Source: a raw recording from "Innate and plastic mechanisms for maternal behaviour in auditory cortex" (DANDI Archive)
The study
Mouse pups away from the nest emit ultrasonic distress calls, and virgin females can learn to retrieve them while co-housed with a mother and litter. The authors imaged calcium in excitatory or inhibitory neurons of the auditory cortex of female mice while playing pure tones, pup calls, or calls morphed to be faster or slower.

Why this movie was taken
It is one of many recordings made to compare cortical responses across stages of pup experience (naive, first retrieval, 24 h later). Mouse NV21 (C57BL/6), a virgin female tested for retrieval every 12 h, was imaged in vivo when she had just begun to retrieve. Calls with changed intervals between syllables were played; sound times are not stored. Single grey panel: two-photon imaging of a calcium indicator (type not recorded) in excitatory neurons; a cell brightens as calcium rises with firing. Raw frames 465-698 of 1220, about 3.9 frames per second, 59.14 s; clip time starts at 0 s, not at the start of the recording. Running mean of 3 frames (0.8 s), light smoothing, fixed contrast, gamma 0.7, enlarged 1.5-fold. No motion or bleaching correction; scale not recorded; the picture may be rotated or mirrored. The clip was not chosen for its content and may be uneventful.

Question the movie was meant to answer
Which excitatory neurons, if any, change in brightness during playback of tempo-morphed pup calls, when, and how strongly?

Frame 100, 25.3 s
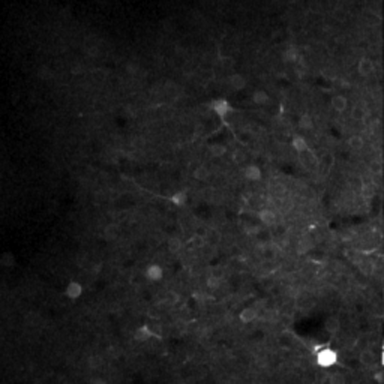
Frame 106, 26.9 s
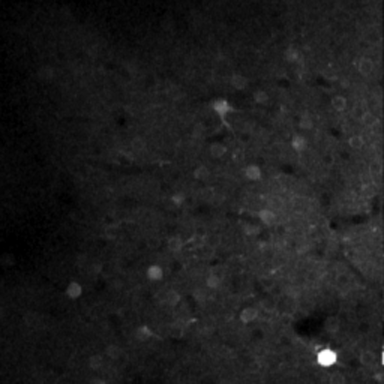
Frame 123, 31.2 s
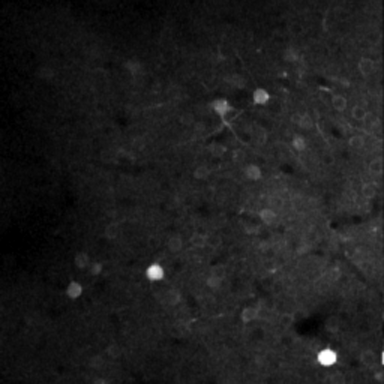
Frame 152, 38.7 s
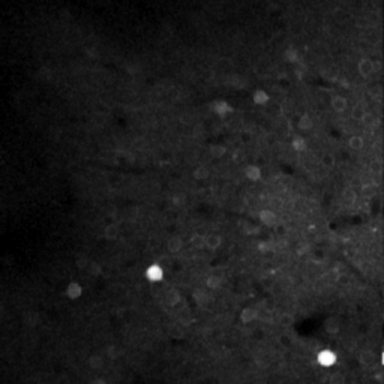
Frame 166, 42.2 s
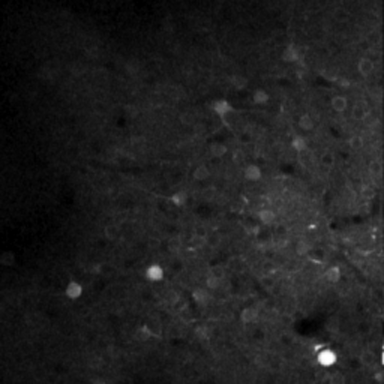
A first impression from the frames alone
The same distributed set of cells and processes fires together twice, near 25 s and 42 s. Seen: at 25.3 s and 42.2 s the mid-field neuron with its process, the triangular cell, the crescent, a neuropil bead and the branching neuron's dendrite all appear, and the set fades within about 1-2 s each time. Many of them are dim in between. Vessels hold still and few structures are lost during the rises. Parts of the set also appear near 14-15 s (triangular cell, crescent, branching neuron, far lower-left soma) and 31-32 s (triangular cell, branching neuron). Inference: a recurring ensemble, driven either by a particular call tempo or by the network itself. If one morph triggers it, this would be a population-level tempo response at the onset of retrieval.

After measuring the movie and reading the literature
A scattered group of brain cells flashes together repeatedly
In the hearing cortex of one mouse hearing pup calls, an overlapping scattered group of cells and thin fibres brightened together for about a second twice in this clip, and most of the shared structures did so again in a second recording of the same spot, but nothing here shows whether any call triggered it, and other groups recur too.

What cannot be tested comes first: sound times, silence, movement and the naive stage are missing, so the cause of these events, including any tempo response, is untested. Nor does the evidence show that this group is unique.

Cortex often shows brief population events in which scattered neurons fire together. Here the mid-field neuron and its process, a triangular cell, a crescent beside the saturated soma, the far-left soma and several beads brighten within about a second near 25.3 and 42.2 s. The branching neuron joins weakly. The field is steady, a control soma is flat and few structures dim, so motion is unlikely. Of structures picked at 25 s alone, 10 of 26 rise again at 42 s, more than shifted traces give; the reverse, 6 of 21, is borderline. The two maps are the most alike of 82 neuropil-event pairs, although across all frame pairs another pair is slightly more alike. A partial version occurs at 14 s; 32 s is weak.

The strongest evidence is held out. In rec_15980757, the same field at the same stage, 12 of 14 structures defined only in the main movie rise together at 15.1 s, and 9 of 14 at 38 s, far beyond shifted or event-shuffled traces. Three beads share a trace and two other pairs are similar, so 14 structures mean at most about ten units.

Two results narrow the claim. Of 12 control templates from other brightenings, 8 also recur in rec_15980757 beyond their bounds, and the 14 s template recruits 14 of 30 structures at the same 15.1 s. The best picture is several overlapping recurring patterns, of which this is the strongest. At 24 h, parts of the set still co-activate above chance in a displaced plane, so loss with experience is not shown. Three other mice showed no similar pair, but with different fields and brightness.

The 3-frame average can merge activity up to about a second apart and hides order; it cannot create the same spatial set 17 s apart or in another file. The excerpt covers 234 of 1220 frames, so the rate of recurrence is unknown.

Recurring assemblies in auditory cortex, with and without sound, are known (PMC9534770), as is partial membership (PMC8376248; PMC12685297). The source paper could not be opened; its abstract reports interval tuning. What is left as new is one example in one mouse; its link to calls, tempo or learning is open.

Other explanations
1. Motion or focus: about 3%. Shifts flat at both events; under 0.1% of pixels fall below -4 against about 1% above +4; control soma flat. Small axial movement was not measured directly.
2. Neuropil contamination or simply larger events: about 5%. Local surround is subtracted. Brightenings larger than 25 or 42 s in the main movie (5.1, 13.8 s) and larger than 15.1 s in rec_15980757 (27, 31 s) recruit the set less. The event permutation does not model event size, so this is not fully excluded.
3. Chance coincidence: under 2%, given the held-out recording.
4. Few cells, many neurites: about 30% that far fewer neurons are involved than structures. 14 structures reduce to about 10 groups, and bodies and neurites out of plane cannot be joined. Differing traces of the mid-field, triangular and far-left bodies rule out one cell.
5. Spontaneous or movement-linked event instead of sound: about 45%, not testable here.
6. Display averaging: the 3-frame mean (0.8 s) can make activity up to about a second apart look simultaneous, and hides order. It cannot create the same spatial set 17 s apart or in another recording.

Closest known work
Nearest opened: PMC9534770 (Filipchuk et al. 2022, opened in part). Same: two-photon imaging in mouse auditory cortex, sparse population events at about 0.4 Hz in silence and also during sound, grouped into recurring assemblies. Differs: 30 Hz, up to 1,200 neurons, known sound times, no pup calls. Left as new: only an example in one co-housed virgin during pup-call playback, with neurites visible.
PMC4697675 (opened): abstract on auditory-cortex responses falling into few activity states; mainly a model.
PMC8376248 (opened in part): visual-cortex ensembles, spontaneous and evoked, lasting weeks with partial membership.
PMC12685297 (opened in part): repeats of one sound recruit differing co-tuned ensembles; bears on partial membership.
PMC8387235 (opened in part): cites the source paper; mentions call-sensitive ensembles as a possibility, measured by units and photometry.

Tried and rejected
Motion or focus. Repeated display frames: none; smallest frame difference 0.94 against a median of 1.04. Fixed stimulus period: weak, differing autocorrelation peaks. Leader/follower order: half-rise spreads of about 0.4-0.7 s in the main movie, inconsistent between events and limited by averaging.
Corrected from the first version: the 10-ROI list (9 of 10 at 15.1 s) was chosen after viewing the other recording, so it is not held out and is replaced by the masks of a check. The statement that 24 h shows only partial matches omitted that they exceed chance (event-permutation p=0.012). The claim that the set stands apart from other events is narrowed by the 8 of 12 control templates that also recur.

